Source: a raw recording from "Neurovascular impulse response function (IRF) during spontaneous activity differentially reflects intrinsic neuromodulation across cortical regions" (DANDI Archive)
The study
The authors image the dorsal cortex of awake, head-fixed mice at rest and ask whether the coupling between neuronal activity and haemodynamics depends on neuromodulation.

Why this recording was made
It is one of many resting-state runs, not chosen for what it shows; no stimulus was given. The mouse is a female Thy1-jRGECO1a with a GRAB-NE sensor, filmed through windows over both hemispheres, anterior up (the picture may be rotated or mirrored). Left: neuronal calcium (jRGECO1a). Middle: norepinephrine (GRAB-NE). Right: total haemoglobin from reflectance (blood volume). Brighter is more, darker less, relative to each pixel's clip median; black lies outside exposed cortex. Widefield, so single cells are not resolved. The clip covers 0 to 54 s, 181 frames about 0.3 s apart; the middle and right panels have every second frame interpolated. Fluorescence was corrected for haemoglobin absorption, but vessel artefacts can remain; images are smoothed, without motion or bleaching correction by the clip makers. Spatial scale not recorded. Separately logged: body movement was highest in the 12-14 s bin, pupil diameter in the 14-16 s bin.

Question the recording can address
How do calcium, norepinephrine and blood volume each vary over space and time at rest, and how do they relate to each other and to arousal?

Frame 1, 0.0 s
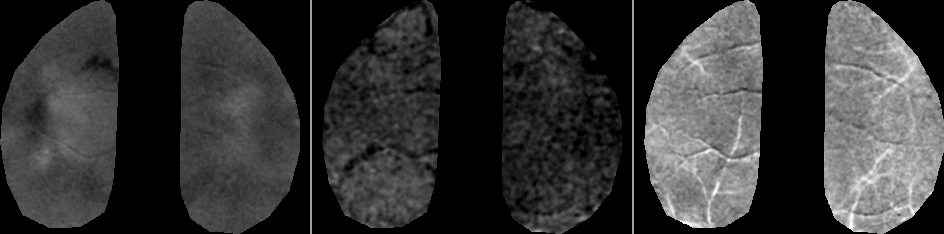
The dorsal cortex of this awake mouse combines three linked systems. Excitatory neurons, mainly pyramidal cells expressing Thy1-driven jRGECO1a, report population calcium, largely from the upper layers and their neuropil. Locus coeruleus axons spread through the cortex and release norepinephrine, which GRAB-NE senses outside the cells; in other work activity in these axons tracks pupil size (PMC5105162) and whisking bouts (PMC10238096). Pial arteries and penetrating arterioles set blood volume: local activity usually dilates them within a second or two, whereas norepinephrine can constrict them through adrenergic receptors on the vessel wall. With no stimulus, the recording can test how far blood volume follows neurons, and how far it follows neuromodulation, as arousal drifts.

At the start, norepinephrine is low across both hemispheres relative to its clip median, which fits the small pupil logged for the first two seconds. The mouse may already be stirring, however, because whisking and body movement in that same bin are above their recording medians. Calcium is also fairly low but patchy, with somewhat higher activity in central-lateral cortex on both sides, probably sensorimotor. Blood volume is comparatively high throughout, and the branching surface vessels that stand out most are probably pial arteries wider than their usual calibre here. This fits weak adrenergic tone, but one frame cannot exclude a delayed response to earlier activity. Dark vessel lines in the norepinephrine map are probably residual haemoglobin or motion artefact.

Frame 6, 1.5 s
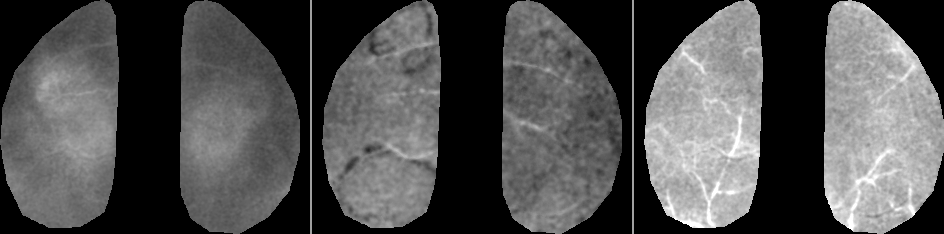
Neurons in both hemispheres produce a brief, nearly symmetrical burst of activity. Calcium is raised in medial-central cortex from 0.3 to 0.9 s and falls by 1.2 s; activity then returns there by 1.5 s, with an anterolateral focus in one hemisphere. The mirrored timing suggests shared callosal or thalamic drive, probably within sensorimotor networks.

Norepinephrine climbs across most of the cortex, although less in one hemisphere, consistent with a modest rise in locus coeruleus output. Blood volume is already rising at 0.6 s, its first measured sample after the start, and peaks across the cortex at 1.2 s, about 1.1 µM above its starting level, with tissue filling well beyond the calcium focus. Because blood is sampled every 0.6 s, no delay after the burst can be resolved. So early and wide a rise probably includes earlier or cortex-wide drive, to which local dilation may add. Any constriction by norepinephrine has not yet overcome the filling, and such an effect could lag.

Vessel lines in the norepinephrine map switch from dark to bright as the vessels' blood signal changes, supporting residual haemoglobin or motion artefact; part of the tissue rise could share that origin.

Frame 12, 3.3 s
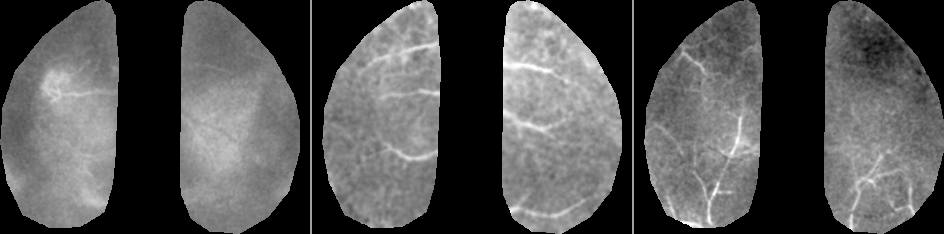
Blood volume now falls in anterior cortex while neurons further back stay active and keep their blood, so the vessels are no longer following one cortex-wide signal. Calcium surges again in medial-central cortex of both hemispheres at 1.8 s, to about 6-7% above its median, and the anterolateral focus in one hemisphere peaks at 2.1 s. Activity eases unevenly, with a brief lateral patch in the opposite hemisphere at 3.0 s, but the core is still at 4-5% at 3.3 s. Anterior neurons remain comparatively quiet. Logged whisking and body movement are above their recording medians, so movement-related drive is likely.

By 3.0 s the active core holds 1.0-1.3 µM more blood than its surround, about a second after the surge, which fits neurovascular dilation. In the hemisphere that drains most, the anterolateral surface vessel, probably a pial artery, and the tissue beside it lose blood together between 1.2 and 2.4 s, so upstream narrowing is not shown to come first.

Norepinephrine rises by 1.8 s, pauses near 3.0 s and is highest in the same anterior region by 3.3 s. Adrenergic constriction with little local drive to oppose it is plausible there. Recovery from earlier filling is also possible, and incomplete haemoglobin correction could exaggerate the match.

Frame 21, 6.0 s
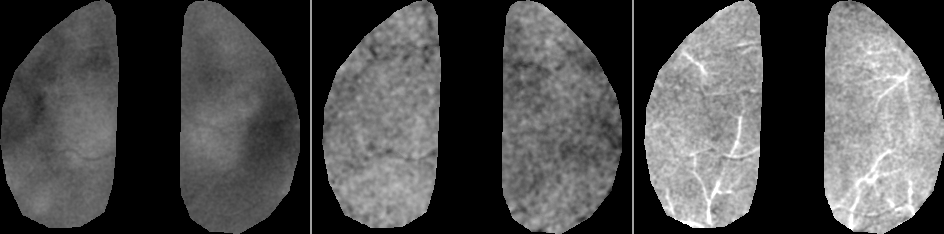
Blood returns to the anterior cortex that had emptied, after norepinephrine passes its peak. Norepinephrine is highest at 4.2 s, while anterior blood volume is lowest near 3.6 s. In the hemisphere that drained most, the anterolateral pial artery and the tissue beside it begin to recover together by 4.2 s. Recovery stalls at 4.8 s, the artery's branches stand out by 5.1 s, and tissue in both hemispheres then fills strongly, by more than 1 µM, between 5.4 and 6.0 s. The artery does not visibly lead its tissue at this sampling.

Neurons meanwhile lose their medial-central activity and fire in brief, shifting patches, the strongest a lateral burst at 5.1 s in the draining hemisphere, gone by 5.4 s. Because recovery begins before that burst, the burst cannot have started it. The earlier medial surge or the 4.2 s anterolateral patch might have contributed, but filling far wider than any calcium patch points to a cortex-wide influence such as waning adrenergic tone. The steep drop in norepinephrine signal between 5.4 and 6.0 s, exactly as blood rises, may be partly imperfect haemoglobin correction.

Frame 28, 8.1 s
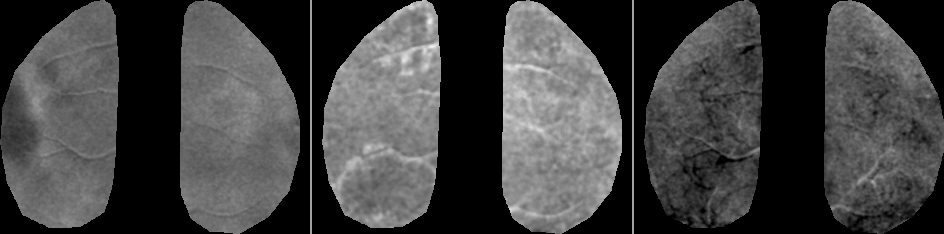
Arteries and tissue now lose blood together across both hemispheres, reversing the filling of a second earlier. Most of the fall comes after 6.6 s, when the posterior arterial branches of one hemisphere and the tissue around them drop in the same sample, by about 1.5-2 µM by 7.2 s. The trunk nearer the midline empties later, by 7.8-8.1 s, not before its tissue, so constriction is likely but an upstream-first order is not shown. A crossing vessel that stays visible is probably a draining vein.

Neurons are not silent meanwhile: an anterolateral burst at 6.3-6.9 s, weakly mirrored across the midline, moves to the lateral edge by 7.5 s and is gone by 8.1 s. Blood falls regardless.

Norepinephrine rises by 7.2 s as blood drops, consistent with renewed adrenergic constriction, but it dips at 7.8 s while blood keeps falling. The posterior territory that drains most also shows the least norepinephrine, which a simple local dose relationship would not predict. Its vessel-bounded edge suggests imperfect haemoglobin correction, perhaps overcorrection, so the release itself remains uncertain there.

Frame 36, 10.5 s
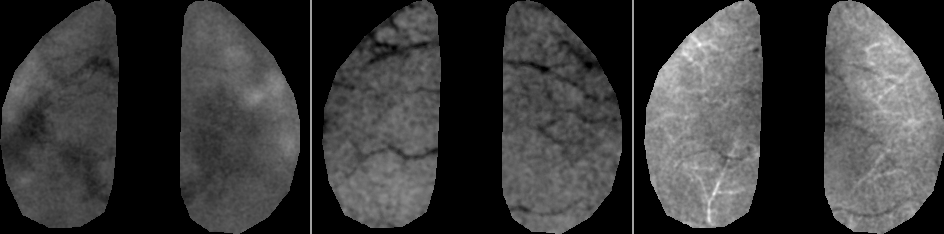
Arteries reopen and the cortex refills, this time after a run of lateral neuronal bursts. Neurons fire anterolaterally at 8.4 s, more strongly in one hemisphere than in the other, just as blood reaches its lowest. Activity then flickers along lateral cortex on both sides until 9.6 s. Anterolateral tissue starts filling by 9.0 s, most clearly in the hemisphere with the weaker 8.4 s burst, and central-medial cortex lags, so place and delay broadly fit neurovascular dilation. The lower trunk of the posterior artery also reappears by 9.0 s, ahead of the tissue around it, although its upper part stays dark, so arterial widening may come first along part of the vessel.

Norepinephrine has already roughly halved by 9.0 s, reaches its median by 9.6 s and keeps falling, while most of the refilling comes after 9.6 s. Waning adrenergic tone could therefore have helped to start the dilation as well as to spread it. Vessel lines in its map flip from bright to dark as blood rises, so residual haemoglobin probably exaggerates the drop.

The late lateral burst at 10.2 s, in one hemisphere, comes too late to explain this filling. By 10.5 s calcium is low across most cortex while blood is high.

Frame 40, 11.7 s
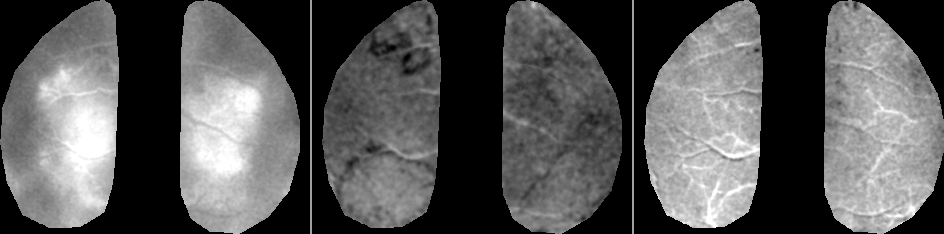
Neurons switch from scattered lateral bursts to a strong bilateral surge in medial-central cortex. Calcium rises there by 10.8 s as lateral cortex quietens, then climbs steeply to 11.7 s. A compact anterolateral focus joins at 11.4 s in one hemisphere and strengthens in the other by 11.7 s. The mirrored, sharply bounded pattern suggests sensorimotor recruitment, probably around body movement, since logged movement peaks at 12-14 s. Paired dark and bright vessel edges from 10.8 s suggest the brain is already shifting slightly.

Norepinephrine stays low over most of the cortex, so the surge begins without a visible widespread rise in release; haemoglobin correction could hide a small one.

Blood volume was already high, so this surge did not start the filling. Arterial branches stay wide, and by 11.7 s tissue is slightly fuller and the crossing vessels, probably veins, turn bright. Venous filling after arterial dilation is plausible, but these lines also brighten in the other maps, so motion probably contributes.

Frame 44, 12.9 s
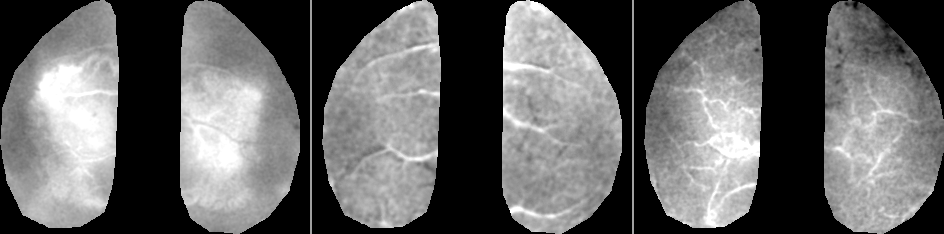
The cortex now divides into a filled, active core and a draining surround as norepinephrine rises broadly. Medial-central neurons stay engaged in both hemispheres, with calcium about 8-9% above its median apart from a brief dip at 12.0 s, and a posterior extension in one hemisphere at 12.3 s. Recruitment around the logged movement is probable. Blood in this core rises by about 1.1 µM between 11.4 and 12.0 s on both sides, roughly a second after calcium began to climb there, and stays high with wide arterial branches, as neurovascular dilation predicts.

Norepinephrine lifts towards its median by 12.0 s and is high by 12.9 s, earliest and strongest anteriorly. The neuronal surge therefore precedes visible release, consistent with locus coeruleus output joining an arousal event already under way.

Anterior cortex begins losing blood at 12.3 s, and lateral cortex follows; the surround falls from about 0.8 to 0.1 µM between 12.0 and 12.6 s. Local dilation plausibly opposes widespread adrenergic constriction in the core. However, surround blood falls almost as norepinephrine rises, and alternate frames are interpolated, so cause and order remain unresolved. Bright vessel lines in the norepinephrine map, probably veins, show that residual haemoglobin or motion may exaggerate the rise.

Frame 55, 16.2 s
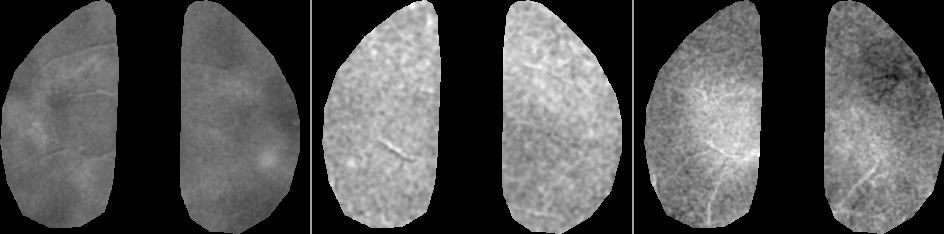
Neurons end the movement-related bout while norepinephrine stays elevated, and the blood-filled core begins to empty after them. Medial-central neurons in both hemispheres stay active until about 14.7 s, dim sharply by 15.0 s and are quiet by 16.2 s, just after the logged movement peak. Small lateral patches outlast them, and a separate posterolateral focus appears in one hemisphere at 16.2 s.

Norepinephrine peaks across the whole cortex at 13.8 s, about 2.6% above its median, then eases to a plateau near 1.4% from 15.0 to 16.2 s, briefly lower in one hemisphere at 15.0 s. The peak comes while neurons are still firing, and the plateau outlasts them, which fits arousal outlasting movement. The logged pupil peak at 14-16 s follows; in other work noradrenergic axons lead pupil dilation by about a second (PMC5105162). The vessel lines have largely faded from its map by then, but correction error could still contribute.

Arterial branches fade within the core by 15.0 s while tissue there remains full, about 2 µM above its median; the core then loses blood. By 16.2 s a dark arterial tree stands out in drained anterolateral cortex of one hemisphere, suggesting constriction. Lost neuronal drive under continuing adrenergic tone is a plausible explanation, though passive recovery could also shrink the core.

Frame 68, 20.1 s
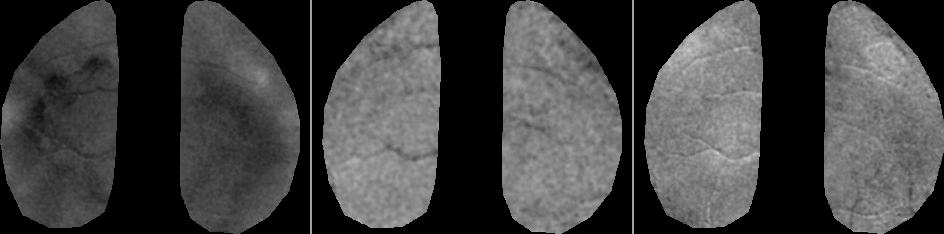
The cortex drops its movement-related core and returns to broad emptying and filling, while neurons revert to short, shifting bursts. The core weakens through 17.4 s but is still fuller than its surround at 18.0 s, mainly in one hemisphere, although neurons there have been quiet for almost two seconds; blood is then moderately high elsewhere too. Norepinephrine dips at 17.4 s and has recovered by 18.0 s. Arteries then appear to constrict: by 18.9 s dark branching trees stand out in drained tissue, with the veins still visible, and blood is lowest at 19.2 s.

Norepinephrine is highest at 18.6 s, one sample before that low, so adrenergic constriction is plausible. Bright, looping vessel outlines in its map, however, suggest that overcorrection for lost haemoglobin exaggerates the peak.

Neurons fire in lateral and posterior patches at 18.6-18.9 s without preventing the drainage, then anterolaterally in both hemispheres at 19.2-19.5 s. Blood has already returned to about its median by 19.8 s, a rise of more than 1.5 µM in one sample, and at 20.1 s a bright vessel loop lies near the stronger anterolateral burst. Local dilation may contribute there, but so rapid and widespread a refilling exceeds the modest fall in norepinephrine and suggests another cortex-wide influence, with some motion at vessel edges.

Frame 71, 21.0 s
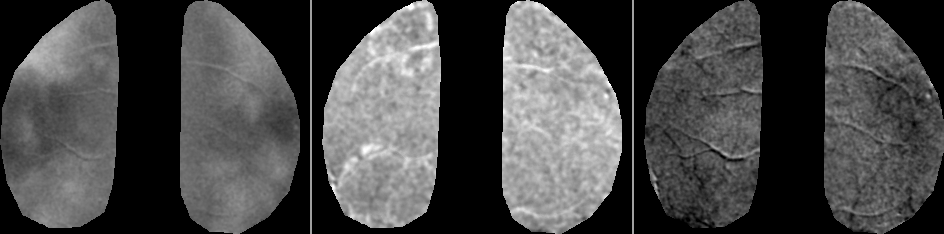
The cortex drains again within about half a second, just as neurons become more active, so local neuronal drive does not hold the blood in. Calcium builds anterolaterally and posterolaterally in both hemispheres by 20.7 s. The posterior patches then dim while the anterolateral activity persists, mainly in one hemisphere, outside the former movement-related core.

Blood volume is still high at 20.4 s and low by 21.0 s, least so in medial-central cortex. Thin dark branches in the drained lateral tissue are probably constricting pial arteries. Any dilation from this neuronal burst could still follow.

Norepinephrine mirrors blood, dipping at 20.4 s and becoming high almost everywhere by 21.0 s. Renewed adrenergic constriction is possible, but the near-simultaneous swing, with interpolation between these samples, cannot show that release came first. Bright vessels in its map suggest residual haemoglobin error, while paired light and dark vessel edges suggest brain movement. This weakens the adrenergic explanation for the recent rapid fillings and drainages.

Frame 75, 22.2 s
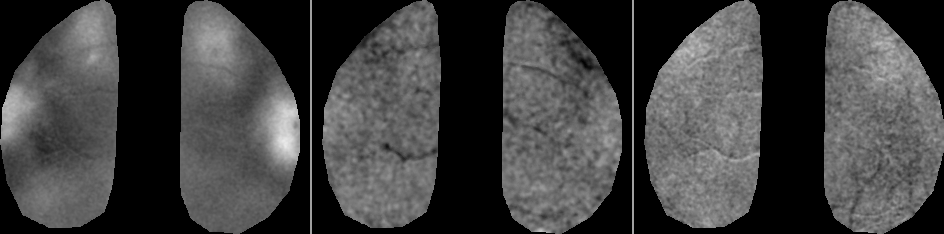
Blood returns from the anterolateral cortex inward, while neurons form a new bilateral lateral network. Anterolateral tissue begins refilling by 21.6 s, earliest in one hemisphere, and most cortex is fuller by 22.2 s. That edge lies in the anterolateral territory active at 20.7-21.0 s, and it fills first in the hemisphere where that activity began earlier and more strongly, so delayed neurovascular dilation is plausible. In posterior cortex of the earlier-filling hemisphere, a dark, probably constricted arterial tree persists through 21.9 s and fades as tissue fills, so dilation there lags.

Neurons fire laterally at 21.3 s in one hemisphere and at 21.6 s in both, lapse on one side, then fire strongly on both sides at 22.2 s with mirrored anterior-medial patches. Coupled sensory and motor cortex is a probable source, but this peak comes too late to have started the filling.

Norepinephrine falls throughout, first where blood returns. Waning adrenergic tone could assist, but vessel lines again flip from bright to dark, so haemoglobin error probably shapes this match.

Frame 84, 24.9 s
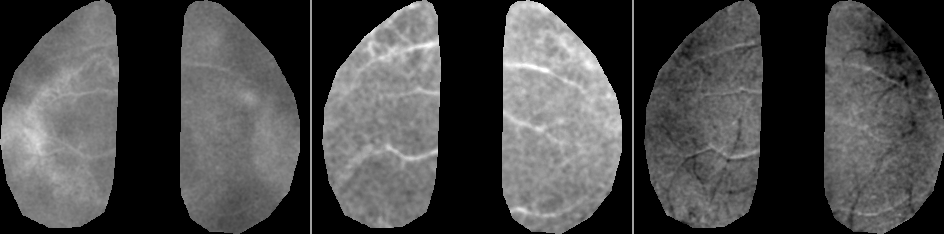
Neurons repeat their lateral burst once and then shut it down, and the cortex goes through one more filling and draining. Lateral cortex lapses at 22.5 s, fires again on both sides at 22.8 s and is below its clip median on both sides by 23.4 s. Medial-central neurons become weakly active instead, until 24.6 s and more in one hemisphere. An arc of lateral activity then builds in the other by 24.9 s. Body movement in the 22-24 s bin is about twice its recording median, so a small movement may accompany these shifts.

Blood volume peaks broadly at 24.0 s, a plausible lag after the 22.2 and 22.8 s bursts, but it is too widespread to be explained by them alone. Anterolateral tissue drains first, by 24.6 s, while medial-central cortex holds its blood, probably because of its recent activity. By 24.9 s most cortex appears to be emptying, deepest anterolaterally where the 22.2 s burst was stronger nearby. Dark branches stand out, probably constricting arteries, while the probable veins stay bright.

Norepinephrine dips at 24.0 s, passes its median by 24.6 s and is surging at 24.9 s, strongest near that deepest drainage. Adrenergic constriction is plausible, but veins brighten in its map and faintly in calcium, so haemoglobin error probably inflates the surge.

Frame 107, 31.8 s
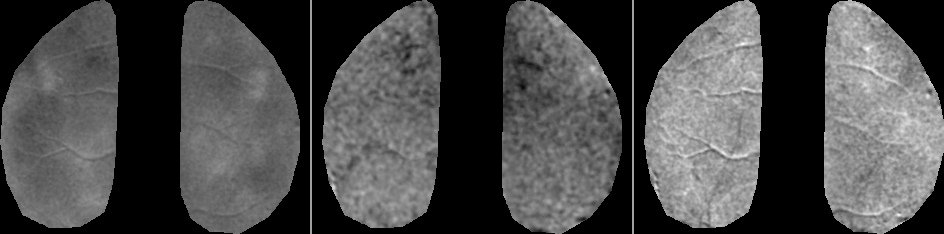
The cortex empties deeply, recovers to about its median, empties again and finally fills broadly, while neurons pass from quiet to bilateral bursting. Norepinephrine peaks at 25.2 s, one sample before blood is lowest at 25.8 s, so adrenergic constriction is plausible. Calcium then falls across most cortex at 26.1-26.4 s, deepest laterally. Blood is back near its median by 27.0 s as norepinephrine declines, then drops about 1 µM again at 27.6-28.2 s, with dark arterial trees, as norepinephrine partly recovers.

Neurons fire anterolaterally in one hemisphere at 27.6 s, posterolaterally in the other by 28.2 s, and strongly in the first hemisphere's lateral cortex at 29.1 and 30.0 s. That lateral cortex fills more than its counterpart by 30.0-30.6 s, fitting local dilation about a second later. After further lateral and anterior-medial bursts, medial-central neurons surge in both hemispheres at 31.2 s and are nearly quiet by 31.5 s, with whisking and movement logged above their medians.

By 31.8 s blood is high everywhere, too widely for that surge alone to explain. Norepinephrine, near its median since 28.8 s, is then lowest anterior-medially without matching extra blood there, so it is not merely an inverted blood map, although dark vessels still indicate correction error.

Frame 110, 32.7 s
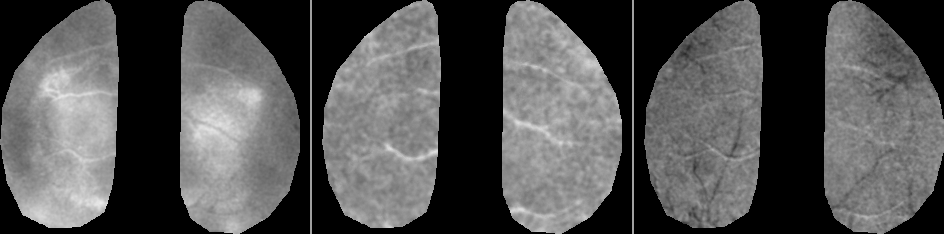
Neurons start a second bilateral surge just as the cortex drains. Calcium dips posteriorly and laterally at 32.1 s while small anterolateral foci persist. By 32.4 s, activity jumps in posterior-medial cortex of one hemisphere and medial-central cortex of the other. By 32.7 s the first hemisphere's medial-central cortex has joined fully, both anterolateral foci are stronger, and far-lateral cortex stays quiet. This resembles the 11.7 s movement-related pattern, and logged whisking and body movement are above their medians from 30 to 34 s, so a weaker movement bout is probable, with drive perhaps spreading forward from posterior cortex on one side.

Blood falls broadly by 32.4 s. Dark branches, probably constricting pial arteries, then stand out posteriorly and, by 32.7 s, anterolaterally in one hemisphere, close to its calcium focus. Neurovascular dilation could still follow.

Norepinephrine rises almost everywhere, last in anterior-medial cortex, consistent with renewed adrenergic constriction. Interpolation at 32.1 s hides which changed first, and bright vessels in its map suggest that haemoglobin error inflates the rise.

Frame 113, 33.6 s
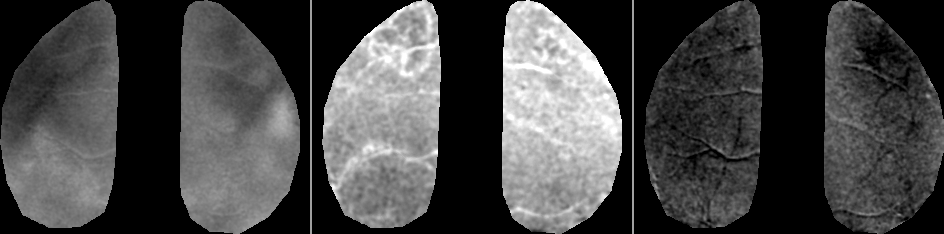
Neurons end their medial-central surge after less than a second, and the cortex drains on through it, least where they had fired. Calcium there is still about 4% above its median at 33.0 s and collapses by 33.3 s. One anterolateral focus outlasts it, then disappears by 33.6 s as surrounding cortex falls below its clip median and a lateral patch flares in the opposite hemisphere. The surge is far briefer and weaker than the 11.7 s bout.

Blood is lost earliest from anterior cortex, around a dark, probably constricted arterial tree in the hemisphere with that late patch. By 33.6 s both hemispheres are low, but the core of that hemisphere and posterior-medial cortex of the other, where the surge had been strongest, each keep about 0.6 µM more blood than nearby cortex. A small local dilation under a cortex-wide fall would produce this.

Norepinephrine has been rising since 32.4 s, the same sample in which anterior drainage began, and climbs sharply between 33.0 and 33.6 s. Adrenergic constriction is therefore plausible, but neither change is shown to come first. In the other hemisphere, the posterior territory shows a smaller rise, bounded by a vessel as at 8.1 s, which again suggests haemoglobin correction error.

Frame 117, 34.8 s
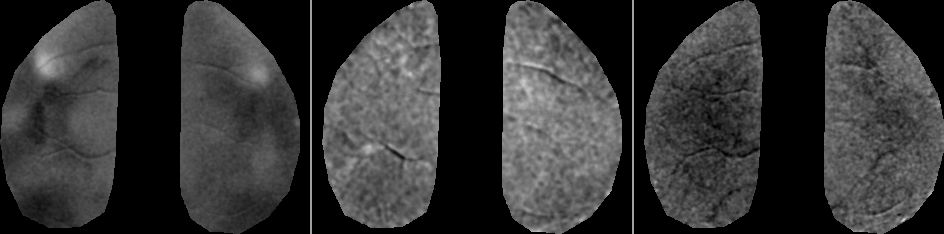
Blood begins a small return from the anterior and lateral cortex inward, while neurons form a mirrored anterolateral burst. Calcium rises along both anterolateral margins at 33.9 s, lapses by 34.2 s, then concentrates in two sharp foci by 34.5 s, with quieter cortex behind them. Coupled sensorimotor cortex is a probable source. Both foci persist at 34.8 s, when weaker medial-central activity appears in one hemisphere.

Blood recovers by only about 0.4 µM and stays some 1 µM below its median. It starts rising slightly by 34.2 s, before the sharp foci, so they did not start it; the 33.9 s activity is an early candidate. In medial-central cortex, the slight excess left by the 32.7 s surge fades within about two seconds, and one hemisphere's core is among the most drained tissue at 34.8 s. In the opposite hemisphere, the dark anterior arterial tree softens by 34.8 s, suggesting dilation.

Norepinephrine is still high at 34.2 s and falls broadly by 34.8 s, so waning tone may assist the refilling but probably did not begin it. Its vessel-bounded posterior territory and anterior loops largely fade too, and other vessels turn dark, again implicating haemoglobin error.

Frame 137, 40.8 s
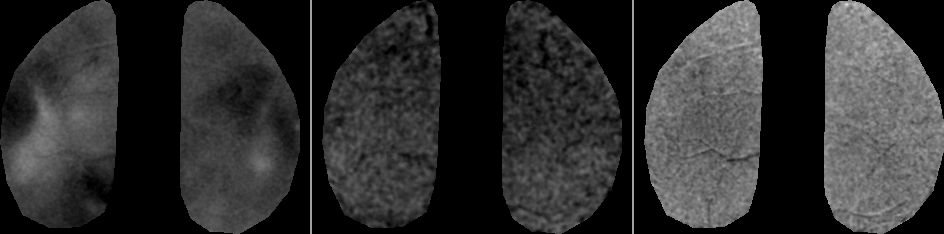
Neurons give another clear local vascular response: mirrored anterolateral activity is followed by filling in the same territory. The return seen at 34.8 s first stalls, and blood falls back cortex-wide by 35.4 s, deepest posteriorly around a dark arterial tree. At 35.7 s both anterolateral margins are strongly active, as they have been in pulses for over a second, while lateral cortex behind them is quiet. Blood along those margins starts rising by 36.0 s and stands out on both sides at 36.6-36.9 s, as the foci subside, fitting neurovascular dilation.

Filling then spreads cortex-wide by 37.8 s, probably helped by falling norepinephrine. Lateral neurons fire bilaterally at 37.8-38.7 s; blood stays higher along anterior and lateral margins at 39.9 s as central cortex partly drains.

Norepinephrine is already low during that drainage, so renewed release is an unlikely cause; fading dilation is plausible. By 40.8 s it is very low and blood has climbed back to about its median. With the pupil smaller than before, this suggests waning arousal, although the anterolateral norepinephrine dip at 36.9 s, matching local filling, may be haemoglobin error. Neurons have shifted to posterolateral activity, stronger in one hemisphere.

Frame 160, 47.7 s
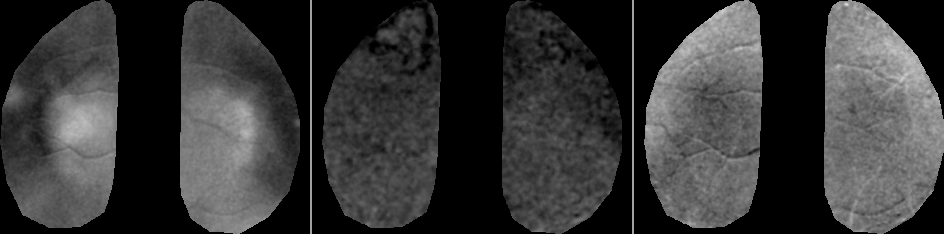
Lateral neurons fire in bursts on both sides, and nearby vessels fill about a second later, strengthening the case for local neurovascular dilation. Calcium forms lateral foci in both hemispheres by 42.0 s and peaks widely at 42.9 s, most strongly laterally in one hemisphere, while anterior blood is low. By 43.8 s blood is high broadly and highest, about 1.8 µM, beside that burst. Neurons then fire a separate, stronger lateral burst in the other hemisphere at 44.7-45.0 s, and its lateral cortex fills in turn, to about 1.4 µM at 45.6-46.2 s, while weaker bursts there continue.

Norepinephrine stays low and nearly flat to 43.2 s, dips at 44.4 s and rises by about 1% at 45.0 s. Blood falls by some 0.8 µM between 44.4 and 45.6 s, except in the newly active lateral cortex, so cortex-wide opposition and local dilation can act together. Low adrenergic tone probably permits filling, although bleaching or haemoglobin error could deepen the dips.

Medial-central calcium falls to a deep low at 47.4 s, then neurons surge there in both hemispheres at 47.7 s beside quiet lateral cortex. Norepinephrine is low, as at 11.7 s, but this core holds less blood than its surround, as expected after its quiet spell; dilation may not yet have followed.

